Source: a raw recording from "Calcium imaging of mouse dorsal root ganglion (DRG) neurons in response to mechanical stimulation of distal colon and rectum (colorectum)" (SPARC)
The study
The authors harvested mouse colorectum with its spinal nerves and T12 to S1 DRGs, kept them in 32–34°C Krebs solution, and imaged DRG neurons while stimulating the colorectum mechanically (distension, mucosal shear) and then chemically (acidic hypertonic solution, inflammatory soup). The aim was to characterise the chemosensitivity of colorectal afferents and locate them across the DRGs.

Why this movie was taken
It is one recording of many, not chosen for its content, and may be uneventful. It shows the L6 DRG of mouse 20200901 (saline group); the file name indicates graded colorectal distension (15 to 60 mmHg). "Lyr1" probably means a first focal layer. VGLUT2 sensory neurons express GCaMP6f (brighter when calcium rises); only a small share of a ganglion's neurons serve the colon. Left: widefield fluorescence, reduced in size. Right: the same field, aligned, showing local rise over baseline relative to surroundings (black none, white 8%), lightly smoothed; it hides field-wide changes, and focus shifts, movement or debris can light it up. Rings or crescents there are probably dust. The 175 frames are one in 7 of 1225, so brief events can be missed. Frame times, stimulus onset and scale are not recorded.

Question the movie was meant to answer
Do any neurons in this ganglion change calcium during colorectal distension, and if so which, when and for how long?

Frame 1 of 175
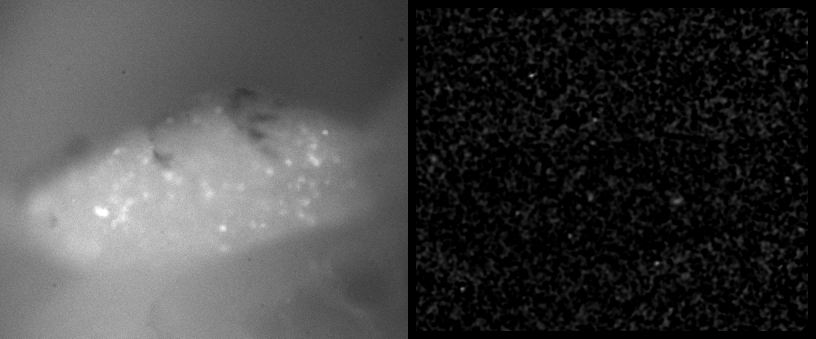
The L6 ganglion is at or near rest, with its sensory neurons holding cytosolic calcium low and no cell yet showing a convincing response. Each VGLUT2 neuron here is pseudounipolar: one axon branch runs out to skin, muscle or viscera, the other into the spinal cord. In colonic afferents, stretch of the gut wall is known to open mechanosensitive channels at the endings. The resulting spikes travel toward the cord and can invade the soma, where voltage-gated calcium channels open and GCaMP6f brightens, so the soma reports firing that began in the colon. Graded distension will test which cells are connected this way, and whether they have low or high thresholds and adapt or keep firing.

The ganglion already contains scattered bright somata, clustered toward its two ends, over a diffuse glow that probably comes from out-of-focus neurons and axons. Steady brightness alone does not mean activity; it may reflect strong expression, shallow depth, or raised resting calcium in stressed cells. The rise-over-baseline map is almost all noise. One faint spot in the ganglion's middle-right part lies off the nearest clearly bright soma, so it could be a dim or deep neuron, slight spontaneous activity or an artefact, and it is too weak to call a transient.

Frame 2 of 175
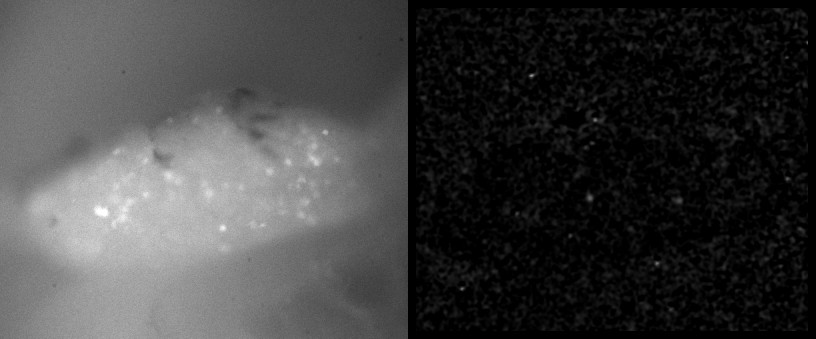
The L6 neurons stay at or near rest: no soma shows a calcium rise beyond the flicker between these two frames, and the bright somata at both ends of the ganglion keep the same pattern. If the colon is already being distended, any afferent firing has not raised somatic calcium enough to detect here. More probably this is still baseline, but stimulus onset is unrecorded.

The weak middle-right spot persists at similar or slightly lower strength, so no transient is building there. A second faint spot near the ganglion's centre stands out a little more, but was already present and remains too weak to count as firing. Several sharper points lie outside the ganglion, and at least two sit beside dust specks, so slight drift can produce such signals without neuronal activity.

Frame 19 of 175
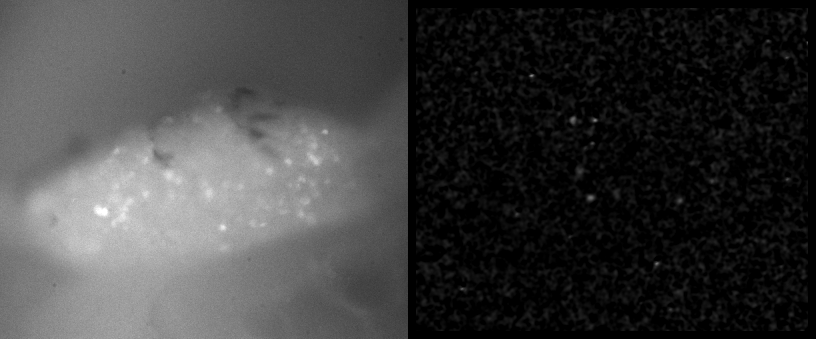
A neuron at the ganglion's upper margin begins a calcium rise at about frame 14. Its soma is flat until frame 13, then climbs unevenly to about 10% above that level by frame 19, although the map shows it clearly only at the end. A staggered climb over several samples fits spikes arriving in ones and twos and letting calcium in faster than it is cleared. The ganglion has hardly moved against the fixed dust, so edge movement is a poor explanation. Low-threshold stretch firing or spontaneous activity could both do this.

One neuron in the cluster at the ganglion's right end probably makes a smaller transient first. Its signal is absent at the start, appears by about frame 4, is clearest around frames 9 to 11, then falls to less than half by frame 15 without being lost, and recovers slightly. A short burst followed by incomplete clearance, or continued sparse firing, would look like this.

Beside a bright soma left of the ganglion's centre, a fainter patch builds gradually and persists, perhaps a slow calcium rise or slight focus drift. The earlier central and middle-right spots barely change, which favours an offset or artefact over firing.

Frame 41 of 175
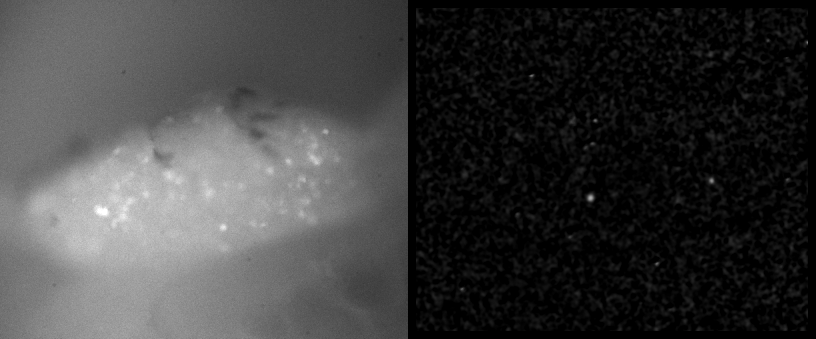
The neuron at the ganglion's upper margin carries its calcium rise to a modest peak and then settles at a lower but still raised level. Its soma peaks near frame 26, about 15% above rest, falls back to around 10% through most of the thirties and is still raised by about 6 to 7% at frame 41. The course is uneven, with repeated small ups and downs, as low-rate firing would give if each spike or pair of spikes adds calcium that pumps only partly remove before the next. In this preparation GCaMP6f can resolve single spikes at up to 4 Hz (PMC6513768). The ganglion shifts only slightly, from about frame 22, well after the rise began, so movement is unlikely to be its source.

Two other sites rise meanwhile: the central spot dips at frame 34, then climbs to its strongest at frames 40 to 41, and a soma in the right cluster strengthens gradually. This change makes a dim or deep neuron plausible at the centre, where an artefact had seemed likelier. The staggered timing argues against one shared focus shift. Afferents with different thresholds could be recruited in turn by rising pressure, but independent spontaneous firing fits equally well. The patch left of centre fades, so its rise was not lasting.

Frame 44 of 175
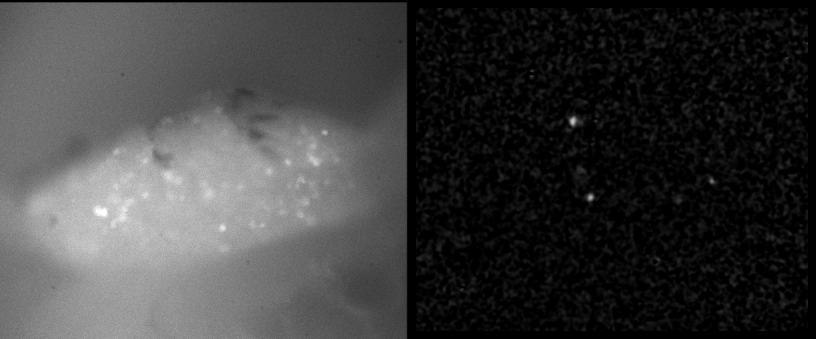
The same neuron at the ganglion's upper margin starts a second and faster calcium rise on top of what the first left behind. Its soma sits a little above rest at frames 41 and 42, is clearly brighter by 43 and reaches about 16% above rest at 44, with a dim halo that probably comes from light scattered in the tissue. A rise this steep fits a fresh, faster volley of spikes opening voltage-gated calcium channels while the cell was still partly loaded.

The central site holds near its raised level while the right-cluster soma stays up or dims slightly, so this is not a ganglion-wide event. Two diffuse patches, one above the central site and one near the right cluster, are too weak to call.

The ganglion slips back to its starting position at frame 41 and then shifts the same way again, further, from frame 42, about one sampled frame before the soma brightens. Distension that tugs the attached nerve and drives the afferent could produce this order, but movement at the margin could also add to the signal; the next frames should show whether it decays like calcium.

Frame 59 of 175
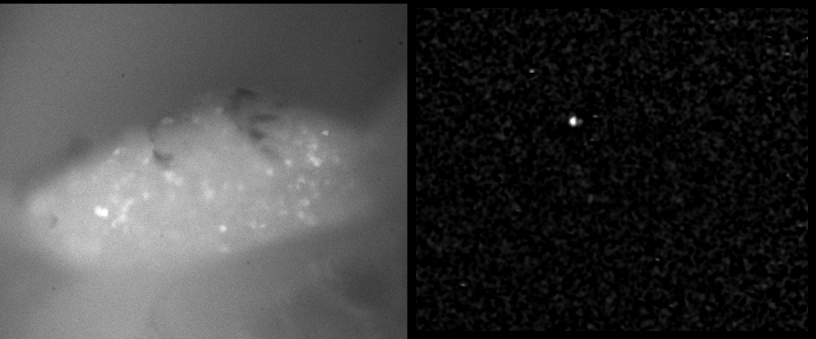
The upper-margin neuron carries its second calcium rise to a larger response than its first, and then begins to lose it. Its soma sits at the map's ceiling throughout, but its own fluorescence shows the course hidden by clipping: it climbs to a peak of about 25% above rest near frames 51 to 53, holds close to that until about 57, and has dropped to about 19% by frame 59. Sustained firing probably kept calcium entering through the peak. Because the ganglion stays displaced by the same amount while the soma starts to fall, firing has probably slowed under an unchanged stimulus, as an adapting stretch afferent would do, though a spontaneous burst running down fits too. The faint lobe beside the soma could be scattered light or a neighbouring cell.

Meanwhile the central site fades gradually, and the right-cluster soma from about frame 48; by frame 59 the central one is weak and the other is near noise, consistent with firing ending and calcium being pumped out. Points beside fixed dust strengthen with the displacement, but these opposite trends make one common shift an unlikely explanation for the somata.

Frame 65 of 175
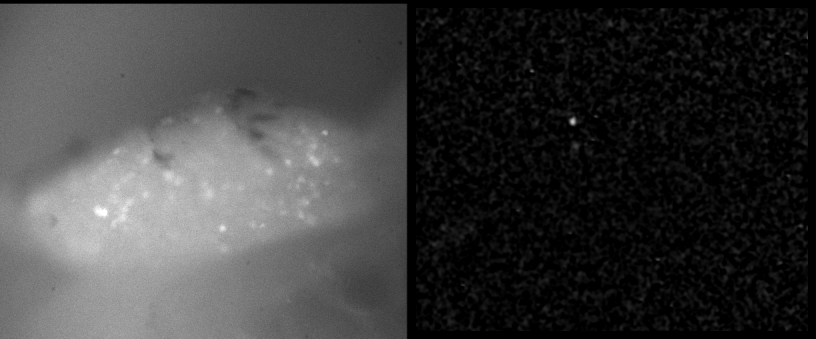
The upper-margin neuron keeps clearing the calcium from its second response. Its soma falls smoothly from about 19% above rest at frame 59 to about 12% at frame 65, half its peak, although the clipped map shows the drop only from frame 64. Firing has probably slowed, letting membrane pumps, exchangers and internal stores outpace entry. The ganglion remains displaced to the same extent through frame 65, so if that displacement marks the pressure step, the decline began before release and adaptation explains it better. A spontaneous burst running down would look the same.

The lobe beside the soma fades by about frames 61 to 62, ahead of the visible drop in the soma. Because the soma was already declining beneath the clipping, scattered light explains this well and no separate neighbouring cell is needed.

Just deeper into the ganglion, a diffuse patch emerges around frame 63 and persists, perhaps an out-of-focus neuron beginning to respond, but still too weak to call. The central site is weak and fading, and the right-cluster soma stays near noise.

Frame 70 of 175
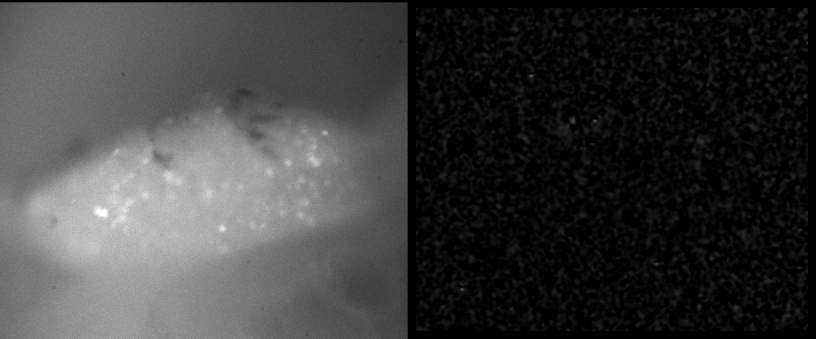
The upper-margin neuron loses most of its remaining calcium from the long second response. Its soma stays visible on the map through frame 66, then dims at each step and is only just above noise there by frame 70, when its fluorescence is still about 6% over rest. From its steep rise near frame 43 the response has lasted about 27 sampled frames, of which more than half were spent declining. A smooth fall with no rebound suggests that entry was dwindling and pumps, exchangers and stores were gaining ground. If the recording lasts the 30 to 35 seconds usual for this series, a fall this slow outlasts what single spikes leave behind in this preparation (PMC6513768), so firing may have tapered and not stopped at once.

The ganglion settles partway back at frame 66, after the soma had already fallen to half its peak. Release of distension may therefore have come on top of a decline that adaptation had started, but this cannot be confirmed without the pressure record. The diffuse patch deeper in the ganglion is gone by about frame 67, so it did not become a convincing response. No other neuron is visibly recruited.

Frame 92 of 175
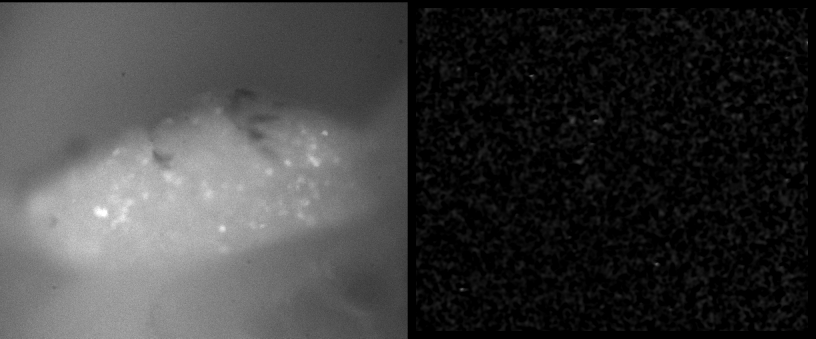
The upper-margin neuron probably resumes weak, irregular firing after its second response. Its soma falls to its lowest at frame 72, then jumps within one sampled frame to about 9% above rest at 73, hovers around 6 to 8% until about frame 86, drops to about 2% at 89 and rises again to nearly 8% by 92. A sudden step followed by a plateau with dips and rebounds fits scattered spikes, each adding a little calcium, far better than slow return from mitochondria or other stores, which should only decline smoothly. On the map this activity is barely above noise.

The ganglion holds its position closely as the step occurs, so movement does not explain it. Weak drive from a stimulus that shifts the tissue little, or spontaneous firing, could both do this.

A faint, elongated patch also appears deeper in the ganglion at frame 92. Because a neighbouring sharp point looks slightly smeared in the same frame, slight movement is as likely as a neuron. The central and right-cluster neurons remain near noise, so no convincing new recruitment is seen.

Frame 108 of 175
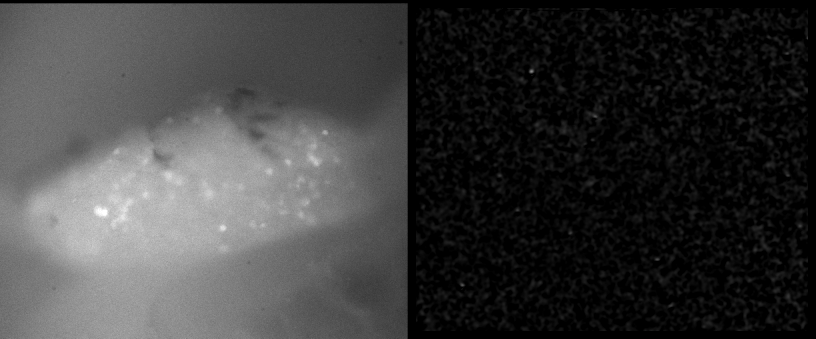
A neuron just left of the ganglion's centre probably makes a small calcium transient while the upper-margin neuron falls silent. A soft patch over this region, close to a pair of bright somata, is barely separable from noise at frame 95, appears by 97, is clearest near 100, then weakens through 103 and 105 and is almost gone at 108. Its brightness gains only 1 to 2%, but that is well beyond what other patches of the ganglion do over the same frames. It fits a few spikes admitting a little calcium that is soon cleared, and the blur suggests a cell below the focal plane. The sharp points near dust hold steady until about 105, so movement does not easily explain the rise.

The upper-margin neuron clears its last small rise by about frame 96 and then stays at rest to 107, its first return to its starting level since about frame 14. The ganglion begins to shift against the dust at 107 to 108. The elongated patch seen at frame 92 is gone by 95, so it was not the start of a response. Without the pressure record, the small transient could be weak distension-driven firing or spontaneous activity.

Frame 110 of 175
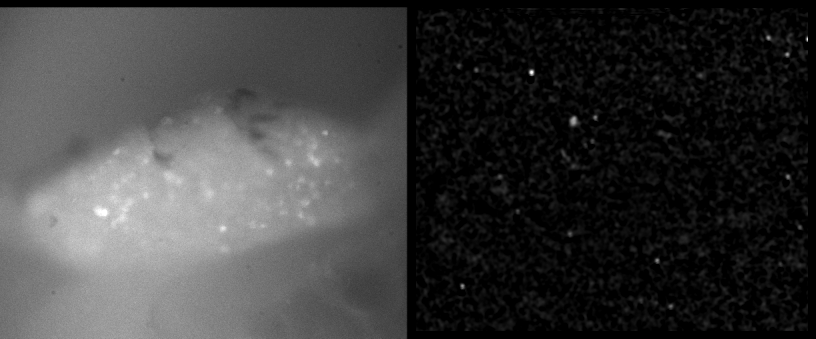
The upper-margin neuron starts a third strong calcium rise. Its soma lifts barely off rest at frame 108, is a soft patch at 109 and a compact bright spot by 110, still below the map's ceiling and about 15% above rest. This steep onset after about a dozen quiet frames fits a new volley of spikes opening voltage-gated calcium channels, so the cell remains excitable after its earlier loads.

The ganglion again shifts against the fixed dust as the rise begins, much as it did around frame 43, and the sharp dust points brighten together. The repeated pairing makes distension that tugs the tissue and drives an afferent more plausible, but it equally keeps movement at the margin as a partial cause. Whether the soma outlasts and then decays independently of those points will help decide.

Thin streaks just deeper in lie by the dark fold and are probably displaced edges. No other neuron convincingly responds.

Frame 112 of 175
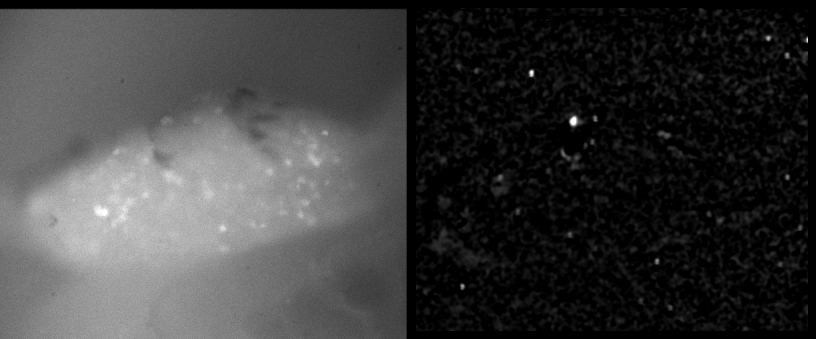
The upper-margin neuron drives its third calcium rise up to the map's ceiling, so this is a full-sized response and not a small transient. Its soma is moderately bright at frame 110, reaches the ceiling at its core by 111 and is slightly broader at 112. Going from noise to ceiling in about three to four sampled frames resembles its second response, so spikes are probably arriving fast enough for calcium entry to outrun clearance again. The faint lobe beside the soma returns with it, as before, which favours scattered light or part of the same cell over an independent neighbour.

The ganglion still creeps slightly against the dust, but the dust points change much less than the soma, so movement alone explains this poorly. A repeated response to successive pressure steps is plausible, though unproven without the pressure record.

The curved streak by the fold and the faint haze at the left end look more like displaced tissue or slight defocus than recruited neurons.

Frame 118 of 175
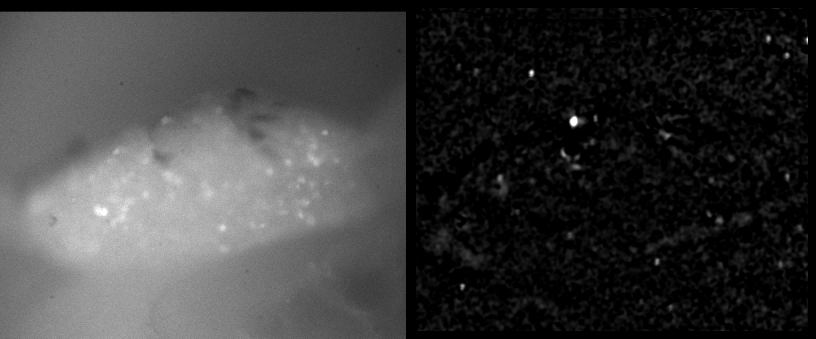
The upper-margin neuron raises its third calcium response above the second and then holds it. Beneath the map's clipping its soma keeps brightening from about 24% above rest at frame 112 to about 31% at 116, then stays level to 118; the second response topped out near 25%. Calcium held up this way probably means spikes arrive faster than before, with entry now balancing removal. A slowly adapting colonic afferent under a higher pressure would do this, but a stronger spontaneous burst remains possible. The ganglion keeps drifting while the soma levels off, and the dust point nearest this cell stays nearly constant, so drift is unlikely to be maintaining the signal.

A soma in the right cluster rises slowly from about frame 112, and a separate patch below it, near the lower right margin, strengthens over the same frames. Either could be a responding neuron, but a faint band along the ganglion's lower edge strengthens too, and the streaks by the fold also sharpen, so slight tissue displacement is an equal or better explanation. No second neuron is convincingly recruited.

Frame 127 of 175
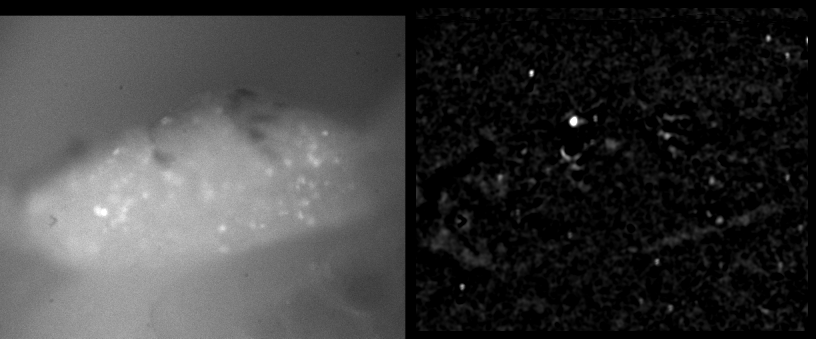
The upper-margin neuron keeps its calcium high through its third response, so firing has probably continued with little interruption. Its soma stays near 31% above rest until about frame 124 and then eases to about 29% by 127, a slight decline hidden by the map's ceiling. The plateau is flatter than that of the second response, and the small loss could be early adaptation or slight defocus, because the ganglion has kept creeping against the fixed dust to a displacement near 5% of its own length. A slowly adapting afferent held under another pressure step would behave this way, but so could a cell with its own long bursts.

A soma in the right cluster brightens further from about frame 123, and a soft patch deeper in the ganglion is clearest at 127. Either could be a weakly recruited neuron. However, the band along the ganglion's lower edge, a second patch below the right-cluster soma and the crescent by the upper notch strengthen too, so displacement or slight defocus may explain them. The upper-margin soma does not grow with these edges, which supports calcium as its main source.

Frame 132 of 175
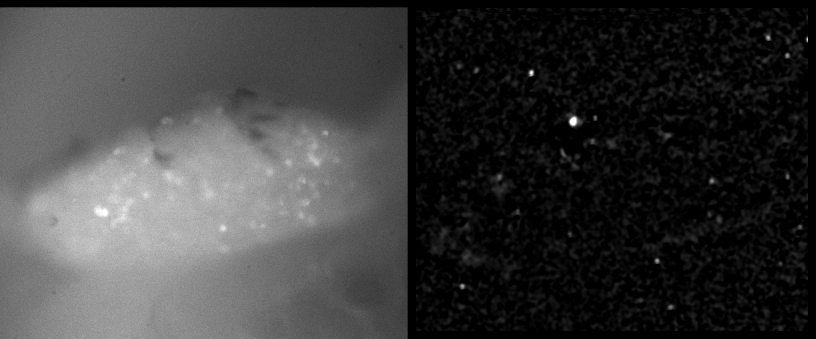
The upper-margin neuron slowly loses calcium from its third response, and the ganglion then relaxes back toward its earlier position. Its soma remains at the map's ceiling, but its fluorescence has eased from about 29% above rest at frame 127 to about 26% at 131, before the tissue moves. The displacement then halves in a single step between 131 and 132, and the band along the lower edge, the crescent by the notch and the streaks by the fold weaken. The soma barely changes across that step, which is good evidence that calcium, and not displacement, produces most of its signal.

If distension was tugging the ganglion, this abrupt return could mark a pressure release about 24 sampled frames after onset; in earlier work with this preparation, pressure was stepped for 5 seconds at a time (PMC6513768). The slow loss beforehand would then be partial adaptation.

The soft deeper patch and the patch below the right-cluster soma collapse with the tissue, so displacement explains them better than recruitment. The right-cluster soma itself keeps its signal through the step, which favours a real, modest calcium rise. A weak patch left of the centre persists, perhaps a deep neuron, but it is too faint to call.

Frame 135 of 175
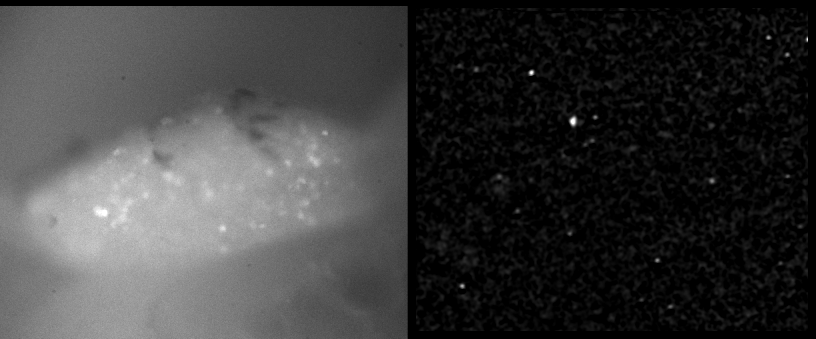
The upper-margin neuron clears its third calcium load faster now that the tissue has settled. Its soma drops from about 26% above rest at frame 132 to about 18% at 135, more per frame than during the slow loss just before; on the map the clipped area narrows and the faint halo and side lobe nearly vanish, although the core stays at the ceiling. Firing has probably slowed sharply, so pumps and exchangers outpace entry. The soma has held the map's ceiling for about 24 sampled frames, longer than in the second response. A higher pressure step could do this, but so could a longer hold or a longer spontaneous burst.

The tissue has largely finished settling back, with the lower-edge band and the crescent by the notch almost gone, while the nearest dust point holds steady. Because the decline began before this relaxation and steepened after it, some adaptation followed by pressure release fits well, though the shift itself may trim the halo. The weak patch left of centre fades slightly, the right-cluster soma keeps its modest signal, and no other neuron convincingly responds.

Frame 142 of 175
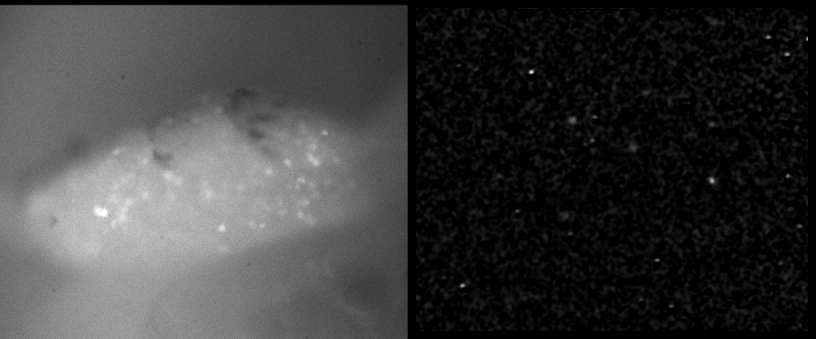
The upper-margin neuron has now cleared about two thirds of the calcium signal from its third response. Its soma leaves the map's ceiling around frames 136 to 137, dims steadily through 139 to 141 and is only a soft patch at 142, about 10% above rest, without rebound, while the nearest dust point changes little. Firing has therefore become sparse or stopped, leaving pumps, exchangers and stores to dominate. The steep part of the fall shrinks the signal by about two thirds in roughly ten sampled frames, close to the second response despite the larger load. A fixed clearance rate in this cell could set that pace, but dwindling firing may stretch both declines. Released pressure remains a plausible trigger, but a spontaneous burst ending would look similar.

As it fades, a soma in the right cluster strengthens although the tissue is now almost still, which makes a calcium rise in a second neuron more likely. Two soft patches also emerge, one deeper near the fold and one below the ganglion's centre. These could be weakly activated neurons, perhaps out of focus, but residual settling or defocus is possible, so I would not yet call them responses. The weak patch left of centre has faded to near noise.

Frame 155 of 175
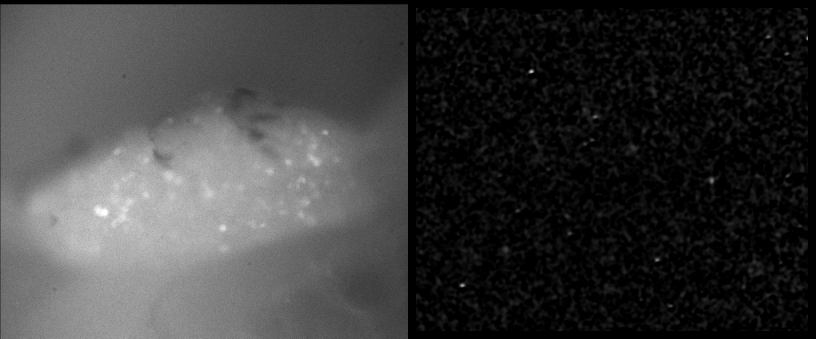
The upper-margin neuron finishes most of its clearance and comes close to rest. On the map its soma, a soft patch at frame 142, is barely above noise by 144 and lost soon after, but its fluorescence shows a shallow tail: about 6% above rest at 145, 4% at 150 and 2 to 3% by 153 to 155. The tail declines gradually with no sudden steps, unlike the abrupt rebound seen near frame 73. Slow removal of a large load, calcium given back by stores or a few late spikes could all contribute here, whereas that earlier rebound still looks like renewed firing.

The right-cluster soma holds its modest signal to about frame 148, then weakens slowly and changes shape by 153 to 155. Calcium clearance could do this, but points outside the ganglion also fade, so settling may contribute. The patch below the centre is gone by about 149, while the one near the fold disappears and faintly returns; neither became a convincing response. Near the lower left margin, a soft patch is clearest at 153 and weaker at 155, perhaps a brief transient in a deep neuron, but too weak to call.

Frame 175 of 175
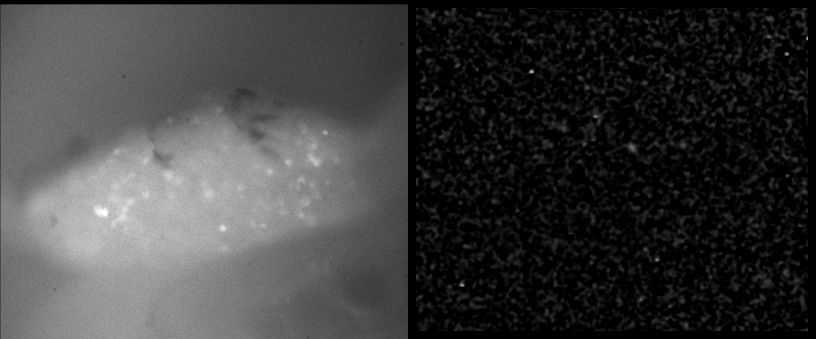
The neuron near the fold probably holds a small, slow calcium rise as the recording ends, while the right-cluster soma sinks toward rest. The soft signal by the fold strengthens by frame 158, dips at 162, then builds to its clearest around 172 and remains at 175. Its persistence and rounded shape favour a dim or deep neuron firing sparsely over an artefact. The sharp points do not grow with it, but this site has crept upward by about 4% over the whole recording, so slow focus drift or uneven bleaching may supply part of the rise. The right-cluster soma fades steadily and is at the edge of noise on the map by 172, but its fluorescence stays about 2% above its level between its two rises, so calcium is being removed without having fully recovered. Another trace beside the fold at 175 cannot be trusted, because noise rises across the map.

The upper-margin neuron sheds the last of its tail and stays quiet. With one modest and two strong responses, and weak firing after the second, it is the ganglion's only convincing strong responder here. An adapting colonic afferent is plausible, but only the pressure record could tie its firing to distension.

